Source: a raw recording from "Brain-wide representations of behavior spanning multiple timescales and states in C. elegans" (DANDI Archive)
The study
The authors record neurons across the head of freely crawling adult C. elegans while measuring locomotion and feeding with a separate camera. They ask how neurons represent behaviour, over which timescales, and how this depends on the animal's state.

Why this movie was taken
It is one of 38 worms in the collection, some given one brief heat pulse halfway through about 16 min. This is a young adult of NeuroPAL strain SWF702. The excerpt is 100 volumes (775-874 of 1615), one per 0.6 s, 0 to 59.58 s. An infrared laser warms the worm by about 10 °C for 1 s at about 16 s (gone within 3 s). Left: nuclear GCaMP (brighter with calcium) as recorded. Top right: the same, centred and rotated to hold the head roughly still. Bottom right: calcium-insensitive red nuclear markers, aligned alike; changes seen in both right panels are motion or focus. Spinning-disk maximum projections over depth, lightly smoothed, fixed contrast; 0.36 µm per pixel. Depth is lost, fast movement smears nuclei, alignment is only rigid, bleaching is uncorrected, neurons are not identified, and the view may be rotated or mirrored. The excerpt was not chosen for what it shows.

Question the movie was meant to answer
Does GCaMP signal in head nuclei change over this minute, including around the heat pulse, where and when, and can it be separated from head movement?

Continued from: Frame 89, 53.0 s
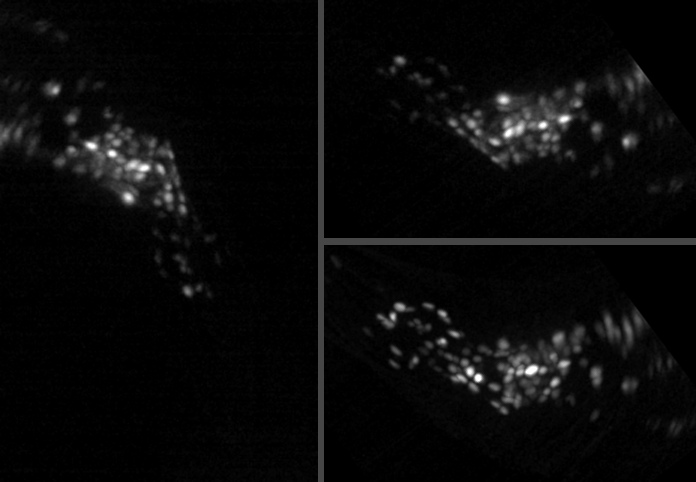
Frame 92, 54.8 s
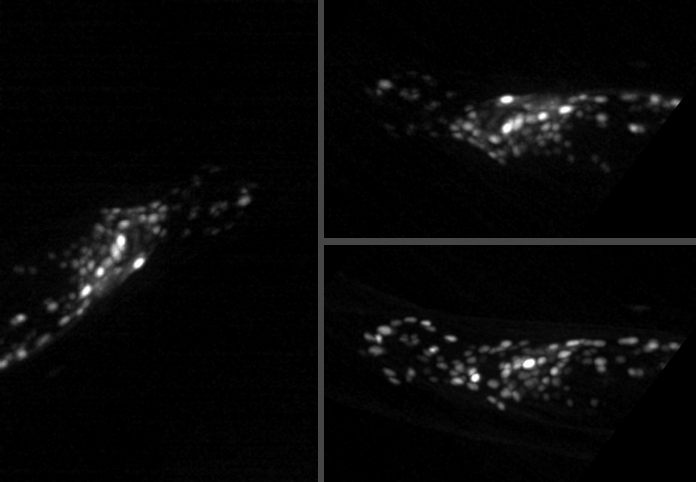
The worm, still backing, unwinds its deep cordward bend in under two seconds, while the neurons that brightened during the preceding swings stay bright. The neck leads again: its nuclei sweep crosswise at first, and the cord row is nearly straight by 54.2 s. By 54.8 s the row arches into a shallow opposite bend, while the front of the head still tips slightly cordward and the ganglia have turned roughly 75 degrees away from the cord side. Cord-side muscle probably relaxes as opposing muscle contracts; a change that starts in the neck fits the noseward wave of a reversal. Lengthwise streaking of the row at 54.2 s, in both channels, shows the neck also sliding along its axis.

The mid-ganglia row and front cord-side neuron remain bright in GCaMP although the red landmark shifts slightly cordward, so a sustained state that lasts with the reversal fits better than coupling to each bend. Their sharper look at 54.8 s probably reflects slower movement. The neuron ahead of the nerve ring stays dim. The anterior neuron remains visible but has lost most of the small gain it made during the forward run and pause.

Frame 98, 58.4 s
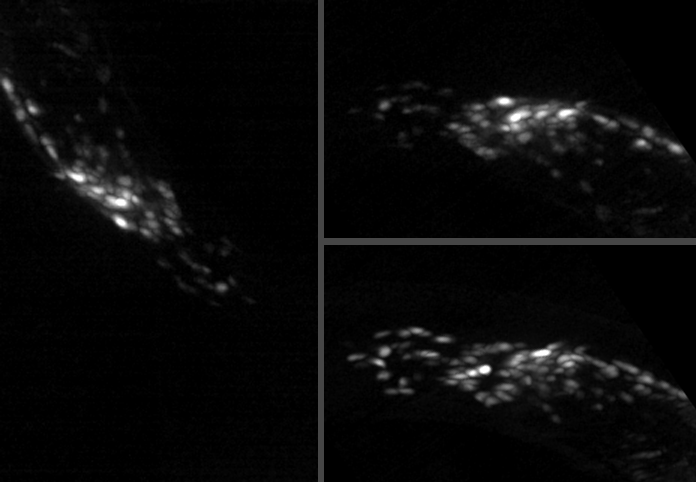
The worm is reversing, as the behaviour record confirms, and has been for nearly ten seconds. Its neck bends progressively away from the presumed ventral cord, yet the head turns the opposite way, cordward by roughly 75 degrees in fairly even steps from 54.8 to 58.4 s. The head thus takes up a heading close to the one the neck already had, as when a worm backs along a curved track; in forward crawling, the neck would follow the head. The 49 to 54 s swings showed the mirror-image pattern. Lengthwise streaking of front nuclei at 56.6 s, in both channels, fits axial sliding.

The mid-ganglia row and front cord-side neuron stay bright in GCaMP throughout, supporting a sustained state. Interneurons such as AVA, AIB and RIM are active while other worms reverse (PMC8570696), but identities here are unknown. That the front neuron was bright just before heat does not count against this, because the worm was backing then too. The row's crowding at 58.4 s accompanies smear and a cordward shift of the brightest red landmark, so further recruitment is unproven.

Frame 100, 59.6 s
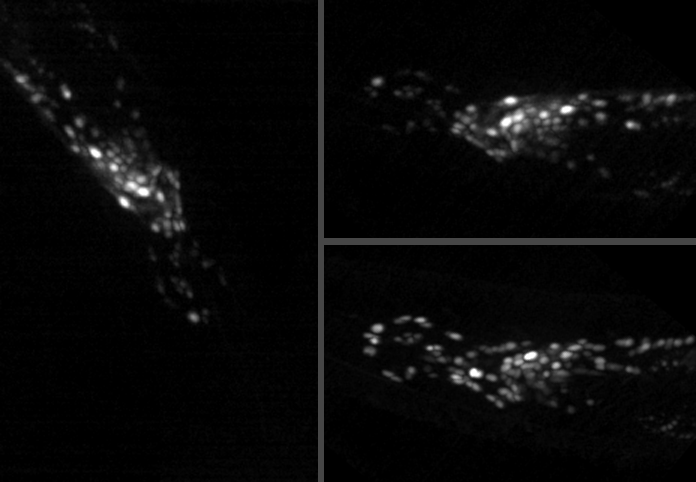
The worm unwinds its neck bend and aligns neck and head while still backing, probably as cord-side muscle contracts and opposing muscle relaxes. Most of the straightening is done by 59.0 s, and the front of the head tips slightly cordward by 59.6 s. The head's final heading again resembles the one the neck had at 58.4 s, which fits backing along a track.

The mid-ganglia row and front cord-side neuron stay bright in GCaMP as the posture changes and nuclei round up. The row's crowding at 58.4 s resolves into separate nuclei, confirming smear rather than recruitment. The anterior neuron, still with its clear red counterpart, is at about a third of its starting GCaMP.

Over the minute, the best-supported calcium changes follow crawling state. The front cord-side neuron and mid-ganglia row rise in each of three reversals and fade between them, while the neuron opposite the cord is bright during the faster forward runs. Two changes are timed to the heat: the anterior neuron's brief brightening and the slower transient of a neuron ahead of the nerve ring. With only one pulse, delivered during a reversal, and unidentified neurons, neither can be confidently attributed to heat.

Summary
The worm's head neurons link sensation to movement: interneurons bias crawling direction, while motor neurons bend the head by contracting opposing muscles. Nuclear GCaMP reports their calcium with a delay. The behaviour record gives forward crawling to 7.3 s, reversals at 7.3 to 22.3, 28.9 to 37.3 and 48.7 to 59.6 s, and slow crawling, forward running or pausing between. Heat therefore arrives about 9 s into a reversal; the worm lunges along its axis at 16.2 to 16.9 s, and GCaMP dims head-wide for about a second. Large swings subside until about 29 s, and pumping stops from 18 s. As the first reversal starts, an anterior neuron, probably pharyngeal, and a neuron opposite the cord fade, and a front cord-side neuron and the mid-ganglia row rise. That pair of bright signals fades between reversals and returns in each one. After a lunge at 38.5 s and a cordward forward turn, the worm pauses (42 to 48 s) while a neuron ahead of the nerve ring brightens; it fades when backing resumes.

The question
Yes in part. GCaMP changes over this minute, and many changes separate from movement because they span several bends while the red marker stays steady. The front cord-side neuron about doubles in each reversal, reaching half its rise 2.5 to 3.5 s after onset. The neuron opposite the cord is bright at 0 to 6 s, loses more than half by 10 s, and triples again by 40.9 s. The anterior neuron falls to a quarter between 5 and 15 s, before heat. Around heat, two changes stand out: that neuron rises about 2.5-fold by 18.1 s and returns to its pre-heat level by about 23 s, and a neuron ahead of the nerve ring peaks near 21 s and fades by 26 s. The head-wide dip at 16.2 s is probably warming of GCaMP, perhaps with motion. Smear hides 16.9 s, and one pulse during a reversal cannot establish causation.

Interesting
1. The front cord-side neuron and mid-ganglia row rise in all three reversals, while the neuron opposite the cord does the reverse in the faster forward runs. They may belong to competing backward and forward states, as described for other worms (PMC8570696). Confidence is fairly high for the link with backing in this minute, low for identity, and three reversals are few. Test: identify them by NeuroPAL, compute motion-corrected GCaMP/red ratios, correlate with velocity over the full recording, then silence each.

2. The anterior neuron brightens within about 2 s of heat, and another neuron ahead of the nerve ring over about 5 s. Either could report warmth, the lunge, or the halt in feeding. Confidence is moderate for the calcium changes, low for the cause. Test: repeat pulses in forward-crawling and reversing worms, with sham pulses and with spontaneous lunges as controls.

3. Head swings stay small from about 20 to 29 s, yet they were large in the same reversal before heat and small again in the unheated pause after 43 s. Quietness may therefore follow slow crawling more than heat or tyramine released during backing. Confidence is low. Test: compare heated and sham worms at matched speed, and tyramine-deficient *tdc-1* mutants.

